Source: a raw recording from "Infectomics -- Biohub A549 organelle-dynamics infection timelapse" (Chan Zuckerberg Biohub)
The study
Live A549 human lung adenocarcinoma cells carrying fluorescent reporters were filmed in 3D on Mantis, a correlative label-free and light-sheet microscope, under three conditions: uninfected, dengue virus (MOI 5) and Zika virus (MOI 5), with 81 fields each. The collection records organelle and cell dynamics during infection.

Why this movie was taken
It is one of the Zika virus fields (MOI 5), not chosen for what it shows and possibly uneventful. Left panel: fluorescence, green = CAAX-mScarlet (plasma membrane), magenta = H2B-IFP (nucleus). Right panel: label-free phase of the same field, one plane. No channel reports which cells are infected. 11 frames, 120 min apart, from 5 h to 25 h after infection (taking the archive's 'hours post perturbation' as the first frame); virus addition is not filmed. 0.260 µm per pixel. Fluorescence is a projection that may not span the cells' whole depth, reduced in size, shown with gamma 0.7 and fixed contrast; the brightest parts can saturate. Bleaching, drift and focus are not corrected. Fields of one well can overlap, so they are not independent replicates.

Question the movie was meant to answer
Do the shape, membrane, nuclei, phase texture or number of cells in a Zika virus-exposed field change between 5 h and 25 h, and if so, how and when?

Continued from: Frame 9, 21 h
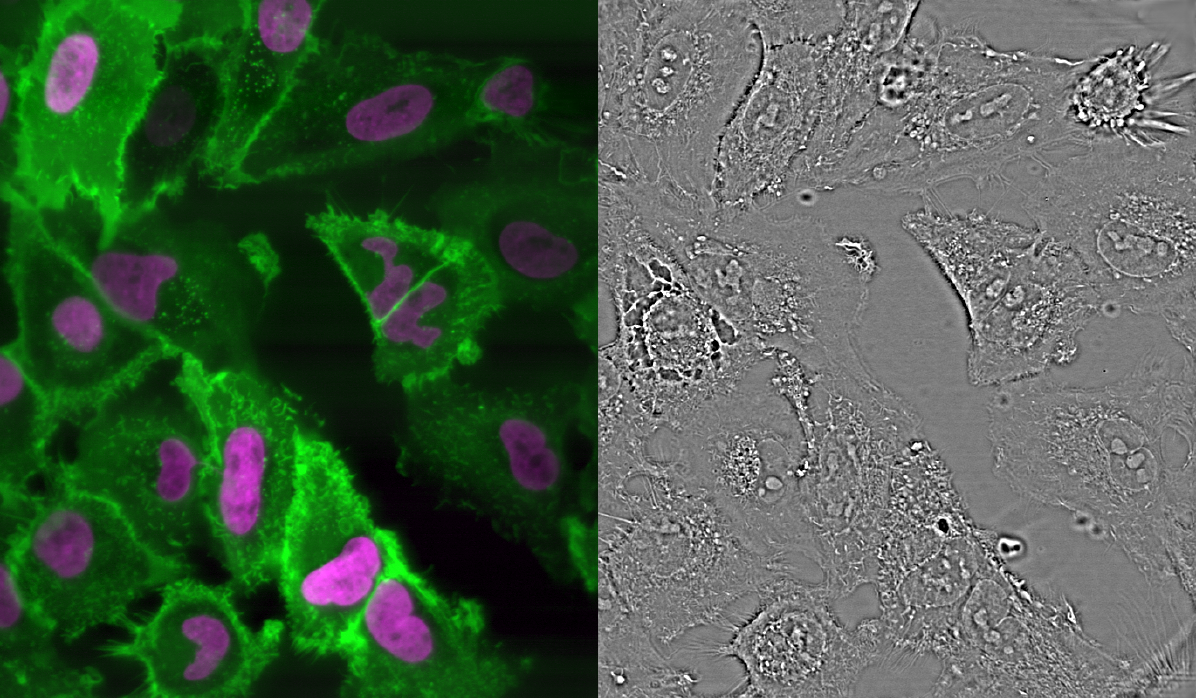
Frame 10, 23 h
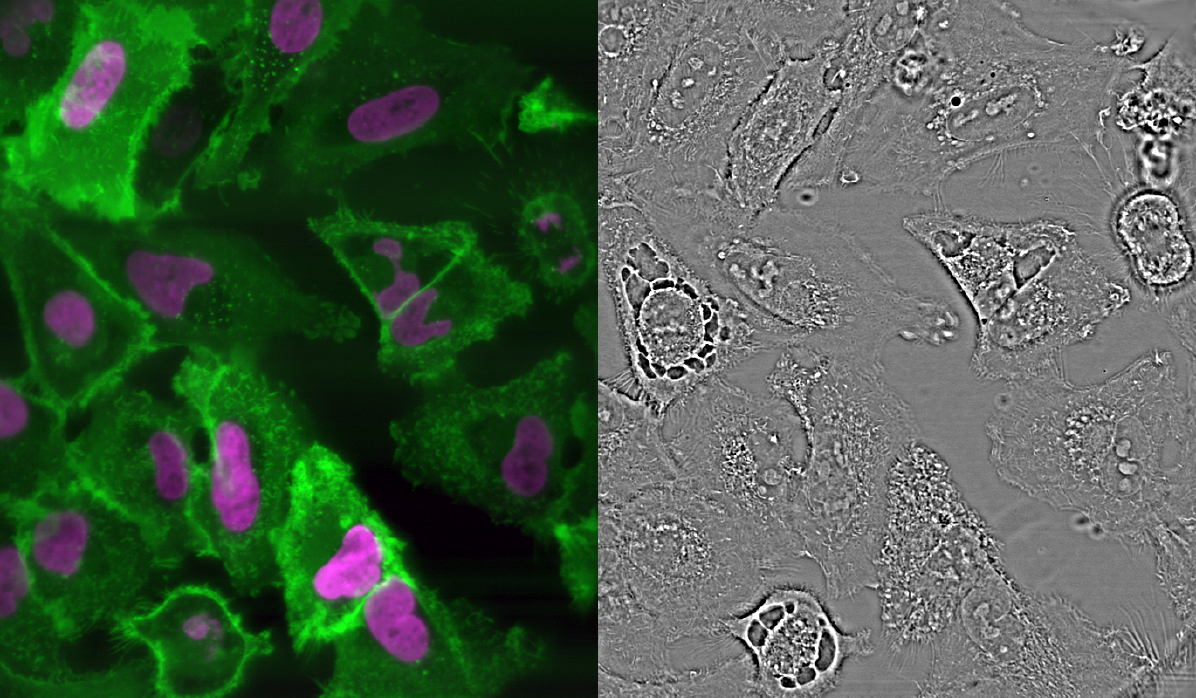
Large vacuoles now make the strongest case yet for a cytopathic effect. The dark-ringed cell's bodies have swollen into smooth compartments encircling its still oval nucleus. The lowest cell changed faster: it has contracted, big vacuoles surround its granular centre, and its C-shaped H2B signal has shrunk to a dim clump with flecks. It may be dying, but the chromatin is not brightly condensed, so vacuoles may instead have pushed much of the nucleus out of the projected depth. The lobed pair has also gained large compartments beside its nuclei. CAAX does not clearly line these vacuoles, which argues weakly against a plasma-membrane origin. Zika virus is known to swell ER into vacuoles before paraptosis-like death in other cells (PMC6971992), but without an infection reporter or ER marker, stress remains possible. A different change affects the bright cell below the central pair, whose body has become coarsely granular.

The contracting upper-right cell has become a lumpy cluster with only a speck of H2B, probably dead. The spread neighbour just below it has rounded and has two separated H2B masses, the first anaphase or telophase caught here, so division continues alongside the damage. The chromatin strand still joins the central nuclei, although the small one has smoothed.

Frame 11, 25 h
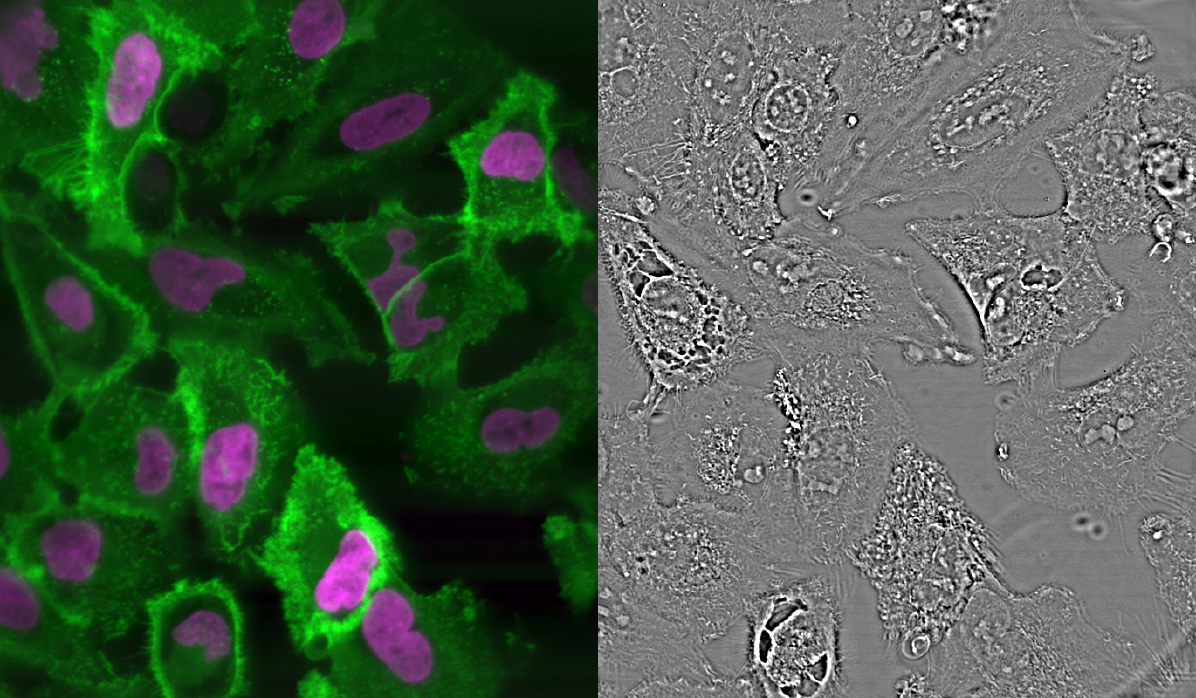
The vacuolated cells are remodelling rather than collapsing. The lowest cell still has large vacuoles flanking its nucleus, but its H2B again fills a broad, notched nucleus within an intact CAAX-rich outline, so death at 23 h is now unlikely. In the ringed cell, the large smooth compartments have given way to one big vacuole and many smaller ones, perhaps by fission or fluid loss, while the lobed pair's vacuoles have shrunk. Such reversibility argues against an inevitable march to paraptosis-like death; Zika-driven ER swelling and osmotic or endolysosomal stress both remain possible. The bright cell below the central pair stays coarsely granular.

At the upper right, a flat cell with bright CAAX and H2B now covers ground near the anaphase cell. Its nucleus is about four times as bright as the mother's was at 21 h, so it almost certainly crawled in. A dim nucleus beside it, at the field's edge, matches the mother and may be one daughter; the other cannot be identified. A granular cluster persists there. At the upper left, two small, H2B-dim nuclei replace one, possibly another division.

The lobed nuclei have persisted since 19 h, and the chromatin strand between the central sisters since 11 h, favouring lasting mitotic damage over slow reformation. By 25 h vacuolation is clear but patchy, without obvious net cell loss.

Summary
A549 cells couple actin-driven crawling, adhesion and division, and here they kept doing all three while a few became vacuolated. CAAX-mScarlet showed mobile edges and contacts, and H2B-IFP showed chromatin. From 5 to 15 h, cells exchanged neighbours and trailed retraction fibres. Cell-free ground fell from about 28% of the field at 5 h to 8% at 25 h, as spreading and crawling cells filled much of the central gap. Mitotic cells rounded on anchoring fibres at 5 and 9 h, and two hours later each was replaced by flat sisters joined by a fine H2B strand. A cell that rounded at 17 h was replaced by a lobed pair at 19 h, probably its daughters. Separated chromosome masses at 23 h showed division continuing late.

Phase-dark bodies ringed one nucleus at 19 h and were a broader network at 21 h. Large vacuoles filled that cell and the lowest cell at 23 h, then remodelled by 25 h while both stayed spread or attached. If Zika virus replicated here, its ER remodelling could have caused this, but the movie does not show infection.

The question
Partly. Cell shape, membrane edges and contacts changed throughout, mostly as expected from crawling and division. The clearest late change was in phase texture: perinuclear bodies from 19 h became large vacuoles at 23 and 25 h in a few cells, and one other cell turned coarsely granular. Three uninfected fields from another well showed no comparable vacuole rings, which is suggestive, but they are few and differ in well and density. Lobed or budded nuclei, mitoses and granular clusters did occur in those controls, so these are not Zika-specific. I see no obvious net cell loss, although one cell at the top had a fragmented nucleus at 19 h and one at the upper right had probably died by 23 h; migration across the edges prevents a true count. Without an infection reporter, the movie cannot attribute these changes to Zika virus.

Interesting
Vacuolation was patchy and partly reversible. At 25 h two strongly vacuolated cells kept continuous nuclei beside unaffected neighbours, and the lobed pair's vacuoles had shrunk. Differences in viral load or stress tolerance could explain this. I am confident of the vacuoles, not their origin; ER and lysosome markers, followed by viral envelope or dsRNA staining, would test it.

The sisters born between 9 and 11 h stayed linked by an H2B strand, visible at 11 h and from 15 to 25 h, and the larger nucleus held about four times the H2B of the smaller. I am fairly confident of a chromatin bridge and uneven segregation, and less so that the strand's pull helped waist the large nucleus at 15 h. The first pair's thread was seen only at 7 h, and the later pair stayed deeply lobed from 19 to 25 h, so faulty mitosis recurred. Faster H2B imaging with lamin and centromere markers, counted against uninfected cells, would show whether infection raises its frequency.

Another nucleus reshaped without division: the dumbbell of 5 h was compact by 9 h. The deformation was reversible, but its cause is a guess. Live actin and lamin imaging during myosin inhibition could test cytoskeletal squeezing.

